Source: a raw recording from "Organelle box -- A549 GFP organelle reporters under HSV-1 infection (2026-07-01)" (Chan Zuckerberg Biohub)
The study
Live A549 human lung adenocarcinoma cells, each well carrying one GFP-tagged organelle marker, are filmed uninfected or infected with mCherry-tagged herpes simplex virus 1 (HSV-1) at MOI 3, on a spinning-disk confocal.

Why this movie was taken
It is one of 9 uninfected control fields (well A4) for the ACTB marker, to compare with 16 infected fields (well B4). No virus was added here. Top left: GFP-tagged ACTB (actin cytoskeleton), a maximum projection that may not span the cells' whole depth. Top right: label-free phase reconstructed from brightfield, one plane. Bottom left: the virus's mCherry channel, one plane. Bottom right: Hoechst (DNA), one plane. There are 7 frames, at 0, 3, 6, 9, 12, 15 and 18 h after virus was added to the infected wells; 0.351 µm per pixel. Cells can move, divide or detach unseen between frames. Fluorescence has fixed contrast with gamma 0.7, and the brightest parts can saturate. Bleaching, drift and focus are not corrected. Fields of one well may overlap and are not independent replicates. The field was not chosen for what it shows and may be uneventful.

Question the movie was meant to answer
Without virus, what do the cells, their ACTB signal and their nuclei look like over 18 h, and does anything change?

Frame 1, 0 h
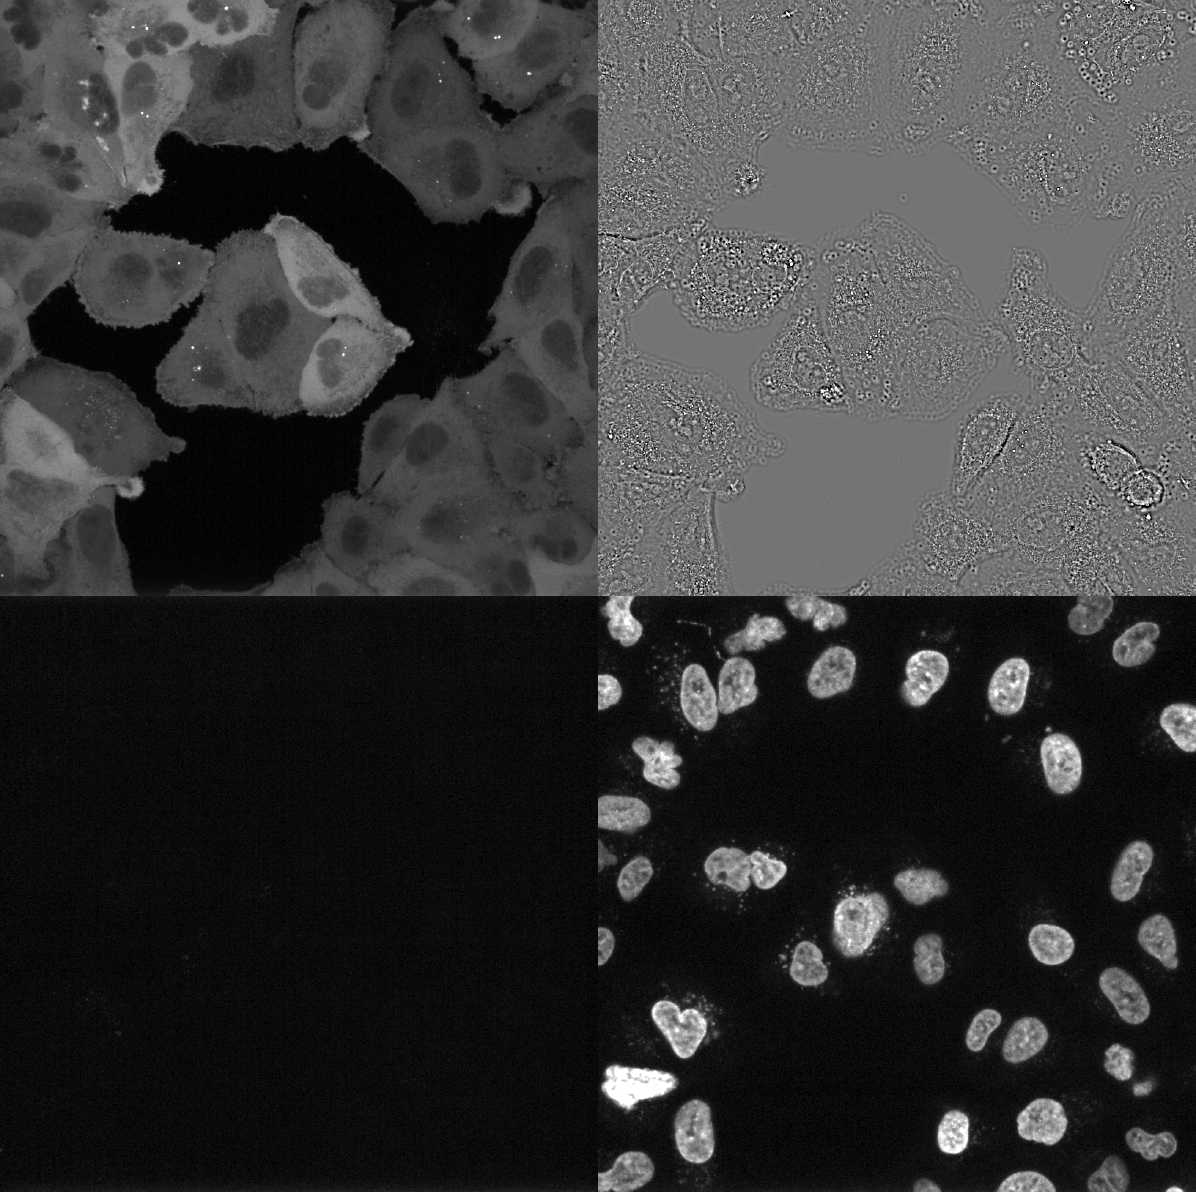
These are A549 lung epithelial cells, whose actin cycles between soluble monomers and filaments. The filaments support the cortex, brace contacts between neighbours, and push out the protrusions that drive spreading and migration. GFP-ACTB reports both pools, so a diffuse glow is probably largely monomer, while edges and ruffles are enriched in filaments. HSV-1 is known to remodel actin and nuclei; this uninfected well shows what growth, movement and imaging do on their own.

The cells form a spread, incomplete sheet around open substrate, with a small island inside. ACTB is mostly diffuse in the cytoplasm and lower in the nuclei, with few obvious stress fibres. Brighter, ragged free margins and knob-like tips suggest ruffling or retracting edges, though thickness adds signal in a projection. Expression differs widely between neighbours, and one cell bordering the gap, visible in phase and Hoechst, has almost no GFP.

Most nuclei are oval interphase nuclei with dark nucleoli, but several are lobed, so irregular nuclei exist without virus. One apparent cell in the gap holds two touching nuclei; it is either binucleate or two overlapping cells that ACTB does not separate. Hoechst puncta around some nuclei could be mitochondrial DNA or dye in lysosomes. Two adjoining rounded bodies in the sheet, each with a small irregular nucleus, are probably daughters leaving mitosis, although one could be a dying cell. The mCherry channel is essentially empty, as expected.

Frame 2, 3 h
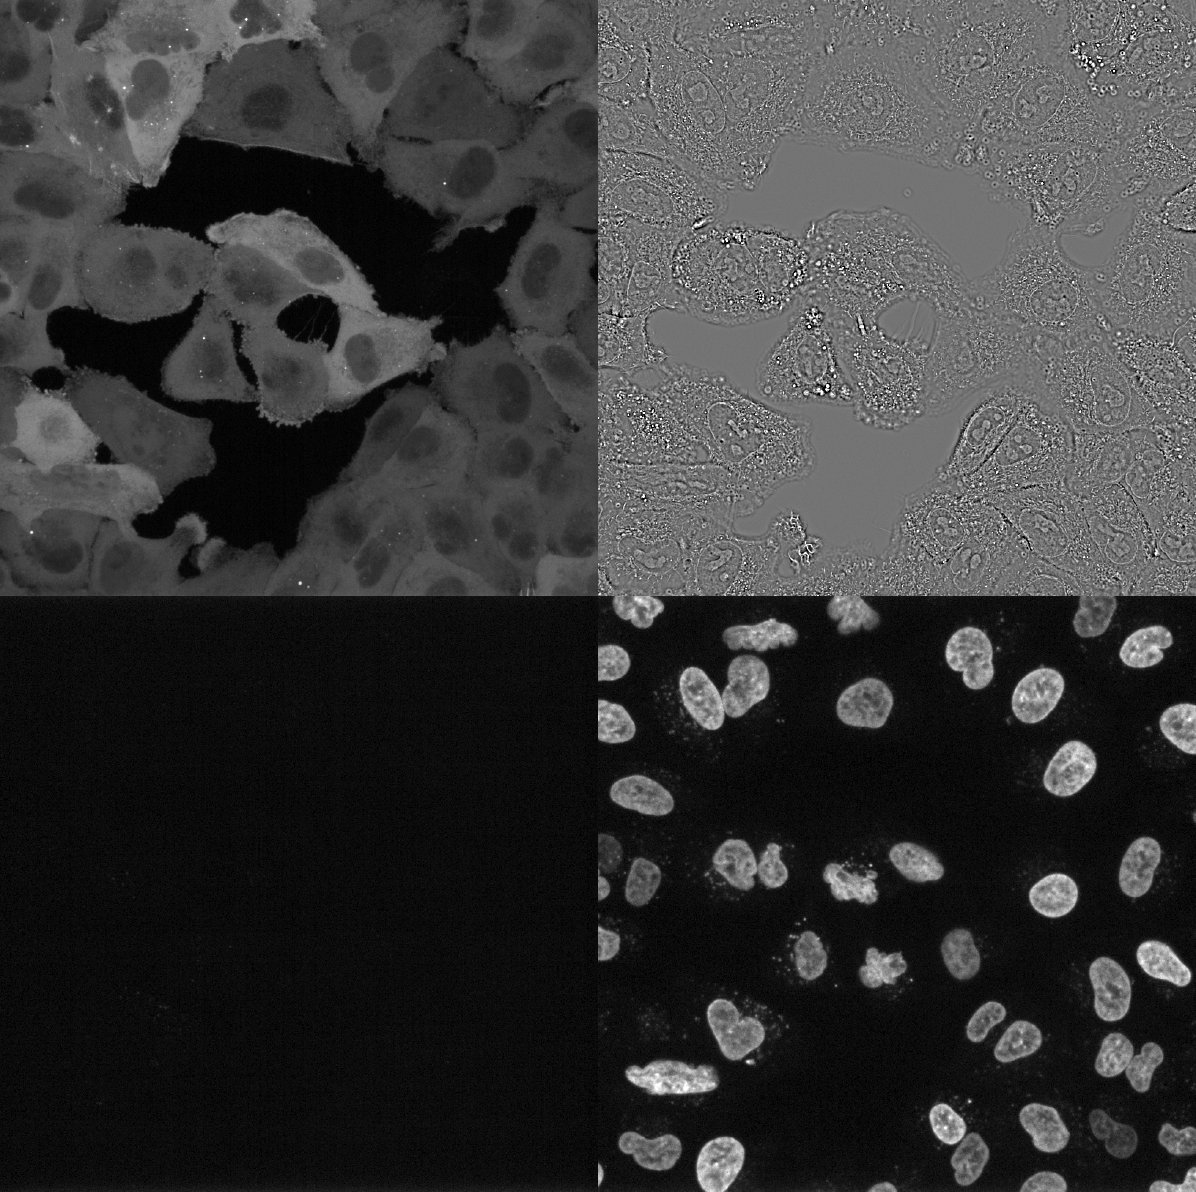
The island's large central cell probably divided during this interval. Its single big nucleus has given way to two smaller, deeply lobed nuclei in separate ACTB-positive cells. Fine strands cross a new opening beside these cells, probably retraction fibres left as the mother rounded up or the cells pulled apart. Mitosis itself went unseen, and the lobing could reflect incomplete nuclear reshaping after division or A549's irregular nuclei. The neighbouring pair of touching nuclei still lies within one apparent ACTB outline, which does not show whether this is one cell or two.

Cells around the gap keep spreading and have narrowed it, from about 24% to 18% of the field by ACTB, probably through actin-driven protrusion. The almost GFP-negative cell now contacts the island in phase, so ACTB alone exaggerates the open space. The upper border cell instead has a smooth, inward-curving edge with a thin ACTB line, suggesting a contractile actin bundle under tension.

The two rounded bodies have flattened, and two interphase-like nuclei now lie side by side in spread cells there, as expected of newly divided daughters. ACTB remains mainly diffuse.

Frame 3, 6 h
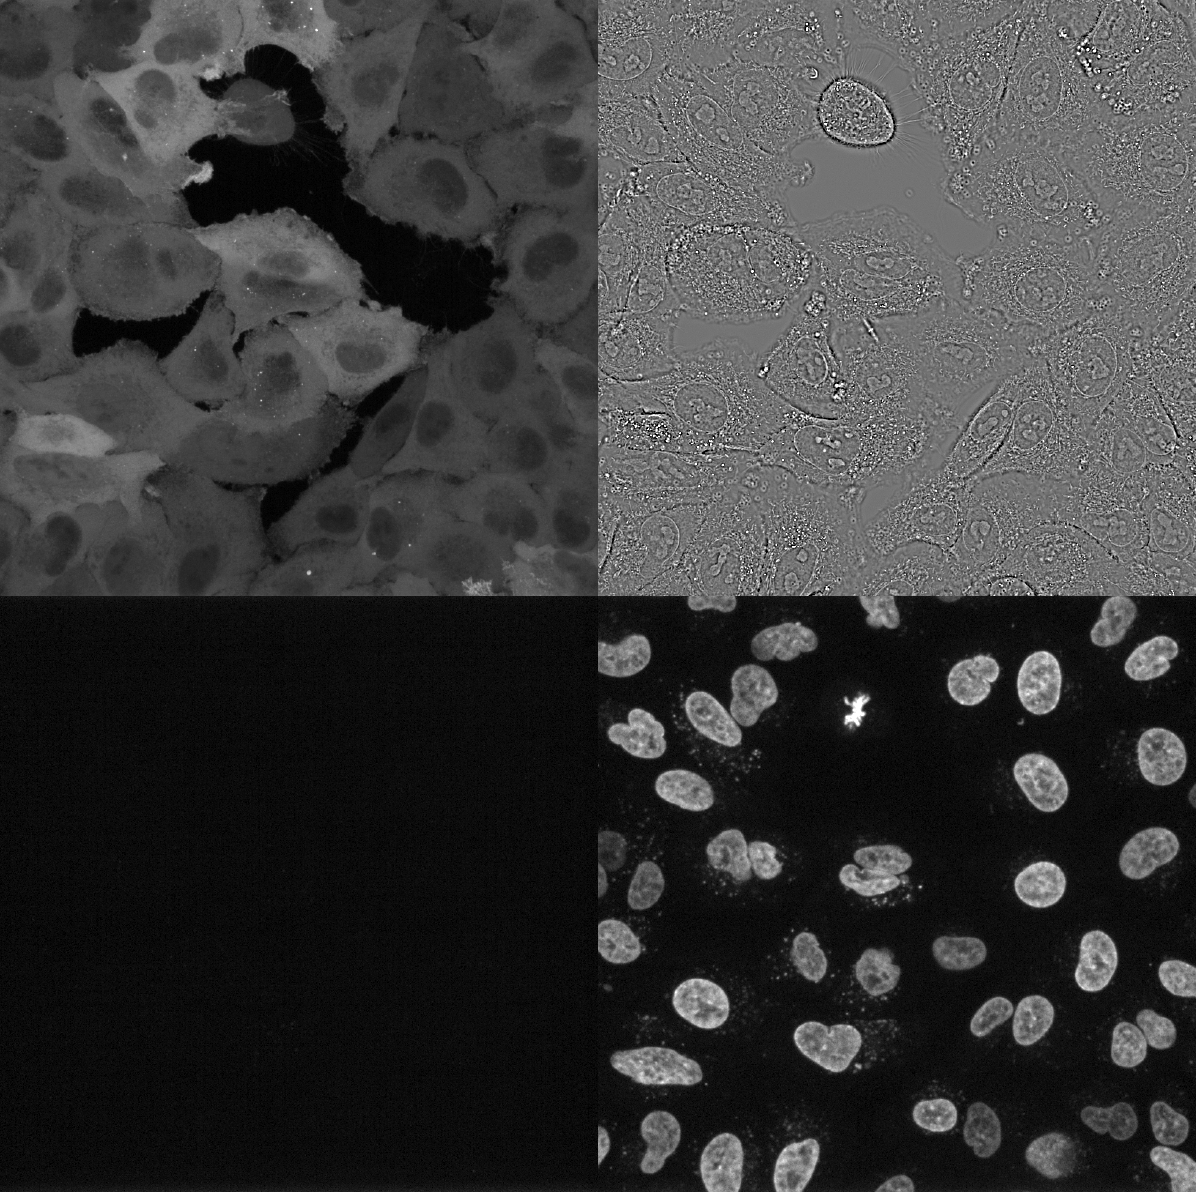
The upper border cell, spread flat at 3 h, has entered mitosis. Its chromosomes are compact and intensely Hoechst-positive with projecting arms, suggesting prometaphase or early metaphase, and its body has rounded up. In other cells, adhesion disassembly (PMC9106588) and a stiffening actomyosin cortex drive this rounding. Retraction fibres radiate to its former footprint, so the bare substrate around it comes largely from rounding rather than death.

The two deeply lobed island nuclei are now smoother, and the fibre-crossed opening between their cells has closed. This favours nuclear re-expansion after division, with the daughters respreading. One daughter's nucleus now lies against a neighbour's, probably from cell overlap, though fusion cannot be excluded.

The nucleus of a dim-ACTB cell with a heart-shaped nucleus has moved about 33 µm, and its body bridges the lower gap to the island, so migration as well as spreading closes space. ACTB-dark area is now about 9% of the field, roughly half of that at 3 h, despite the rounding. The almost GFP-negative cell still occupies part of it. Virus signal remains absent.

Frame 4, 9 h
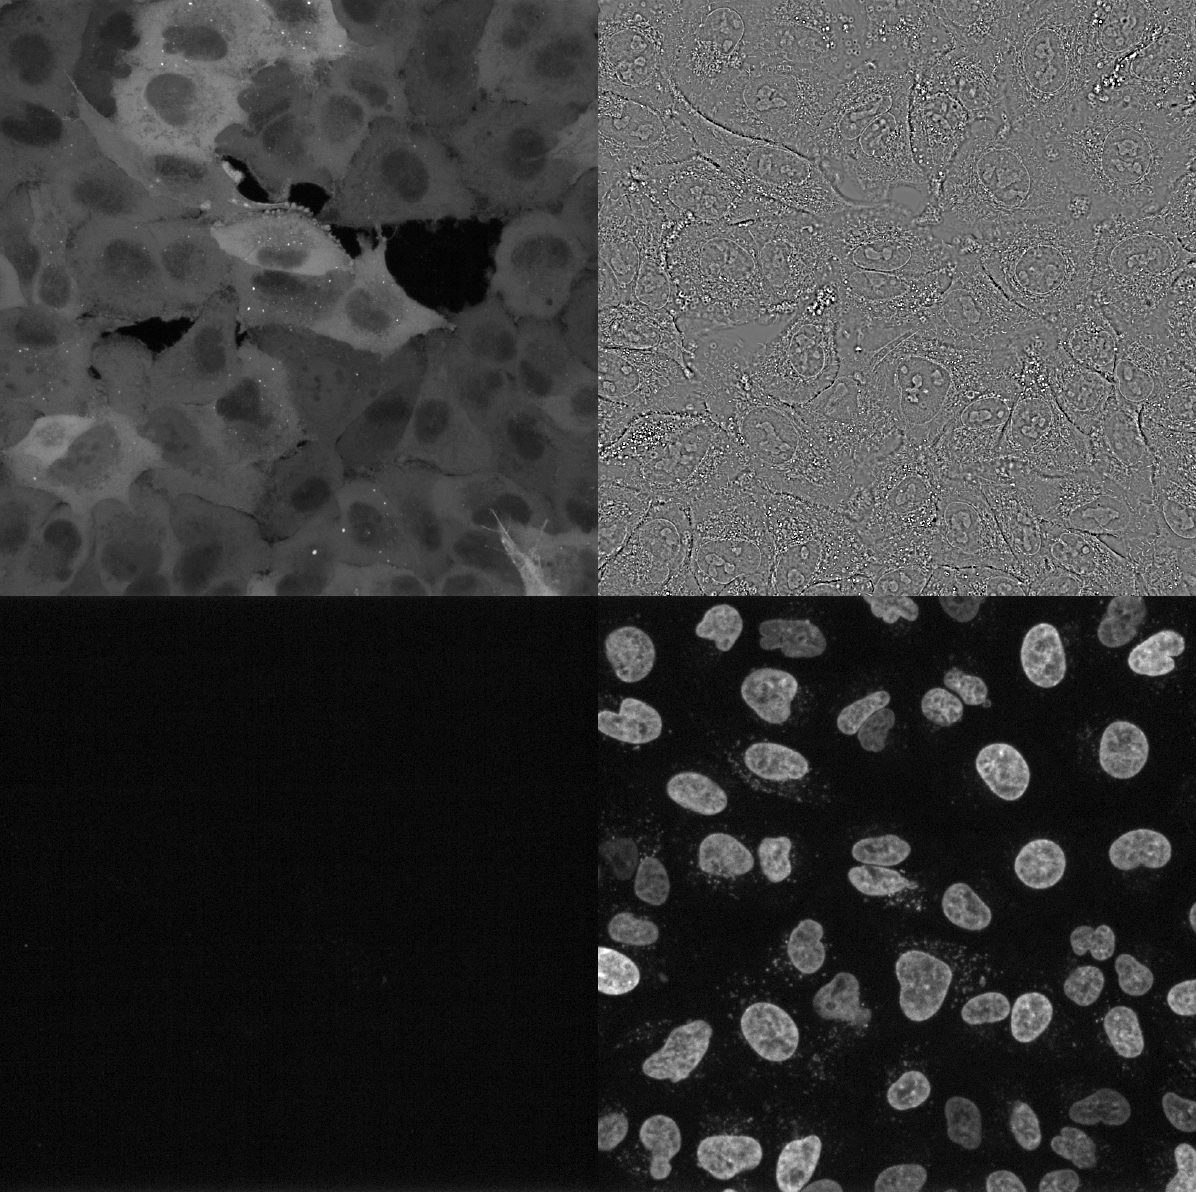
The rounded mitotic cell has gone, and small interphase nuclei in respread cells now fill its former site, so it almost certainly completed division. Its lobed neighbour is also no longer recognisable, and four nuclei lie where those two cells were. The neighbour may have divided too, or a nucleus arrived by migration; the daughters cannot be assigned with confidence. On the sheet's far side, a kidney-shaped nucleus has probably become two smaller ones, and in the lower sheet one nucleus has probably been replaced by another small pair, so two more divisions passed unseen.

Proliferation and migration together have nearly closed the sheet, leaving about 3% of the field ACTB-dark. The cell with the heart-shaped nucleus advanced nearly another 40 µm, sealing the lower gap. A cell on the opposite border moved about 27 µm into the main opening, drawing out a thin tail, probably where rear adhesions released slowly. The largest ACTB-dark patch is now mostly the almost GFP-negative cell, with only small true openings left.

The two touching island nuclei have separated slightly within cells of different ACTB brightness, favouring overlap over fusion. Virus signal remains absent.

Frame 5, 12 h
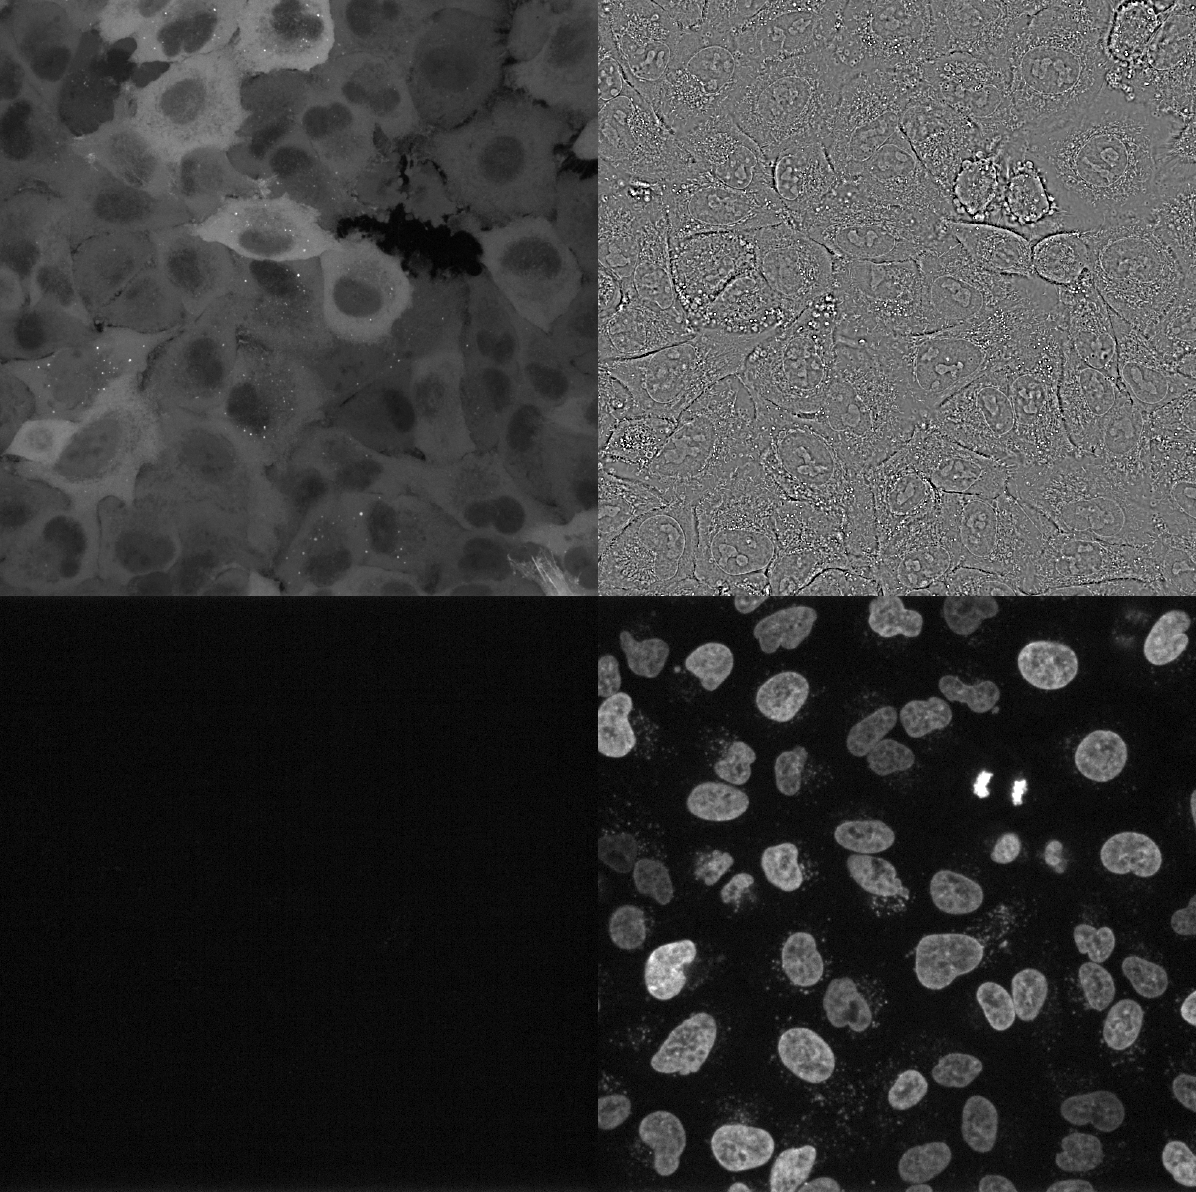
Division is now the main activity across the sheet. A cell beside the ACTB-dark patch is in late anaphase or telophase, with two compact, intensely Hoechst-positive chromosome masses about 13 µm apart. Phase shows two rounded bodies side by side, so an actomyosin ring has probably furrowed it, although no ring is resolved in ACTB. The ragged openings around it probably reflect rounding and retraction from its neighbours. Near the upper edge, another rounded cell holds two dim, out-of-focus DNA masses about 10 µm apart, more like chromosomes separating above the focal plane than a dying cell.

The almost GFP-negative cell has given way to two compact cells with small nuclei, also nearly ACTB-dark, as expected if daughters inherit low expression. The cell that trailed a thin tail at 9 h has probably divided too, leaving two small nuclei in separate cells.

In the apparent binucleate cell, one nucleus has become two small, irregular ones with a new boundary between them, while its partner remains in interphase within its own outline. Nuclei sharing one cytoplasm would be expected to enter mitosis together, so this was more likely two closely apposed or overlapping cells. The opening beside them has sealed, so spreading still outpaces rounding there. Virus signal remains absent.

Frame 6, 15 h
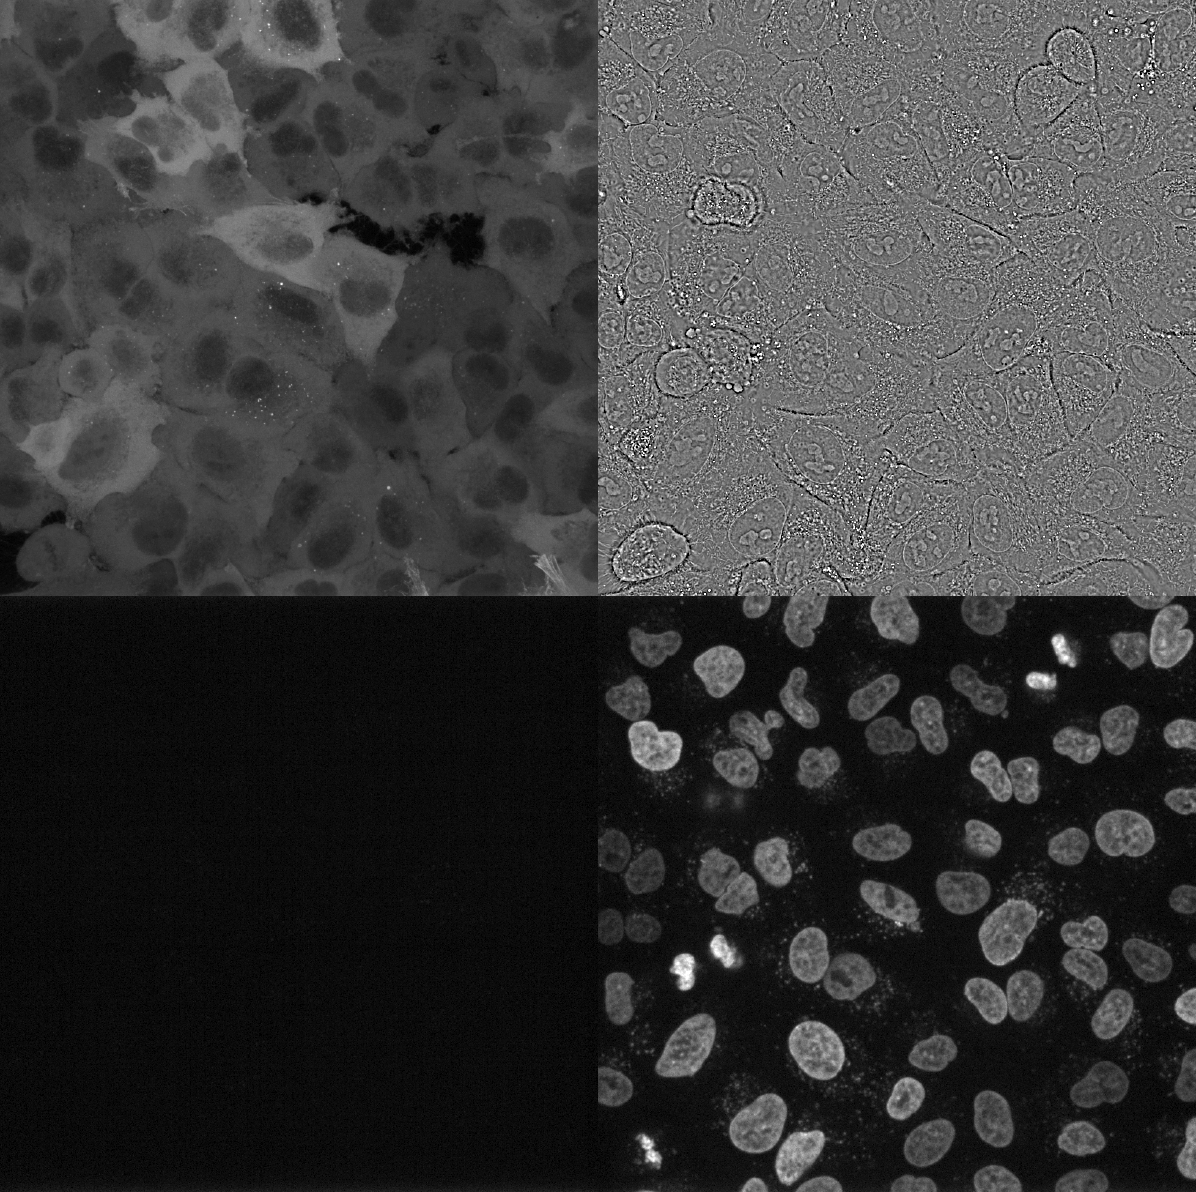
The sheet has entered a burst of mitoses, with daughters respreading as other cells round up. Two cells are in late anaphase or telophase: the large oval nucleus near the upper edge and the bright kidney-shaped one near the left side have each given way to two compact chromosome masses, about 13 and 15 µm apart, in paired rounded bodies. A third, at the lower left, has a ragged condensed plate, suggesting prometaphase or metaphase, and its rounding probably opened the gap beside it. A fourth rounded cell holds two dim DNA masses about 9 µm apart in a pinched body, probably chromosomes dividing above the focal plane.

The 12 h anaphase pair now has full interphase nuclei in flat cells, so exit and respreading took under 3 h. The rounded upper-edge cell has also been replaced by flat cells with interphase nuclei, supporting division there. The nearly ACTB-dark daughters have separated and their nuclei have enlarged. Other divisions passed unseen: a large, flat cell with a round nucleus has become two cells with a boundary between their nuclei, and a bright ACTB cell appears to have become two bright cells, one with a budded nucleus, consistent with inherited expression and an imperfect division. ACTB stays mainly diffuse; virus signal remains absent.

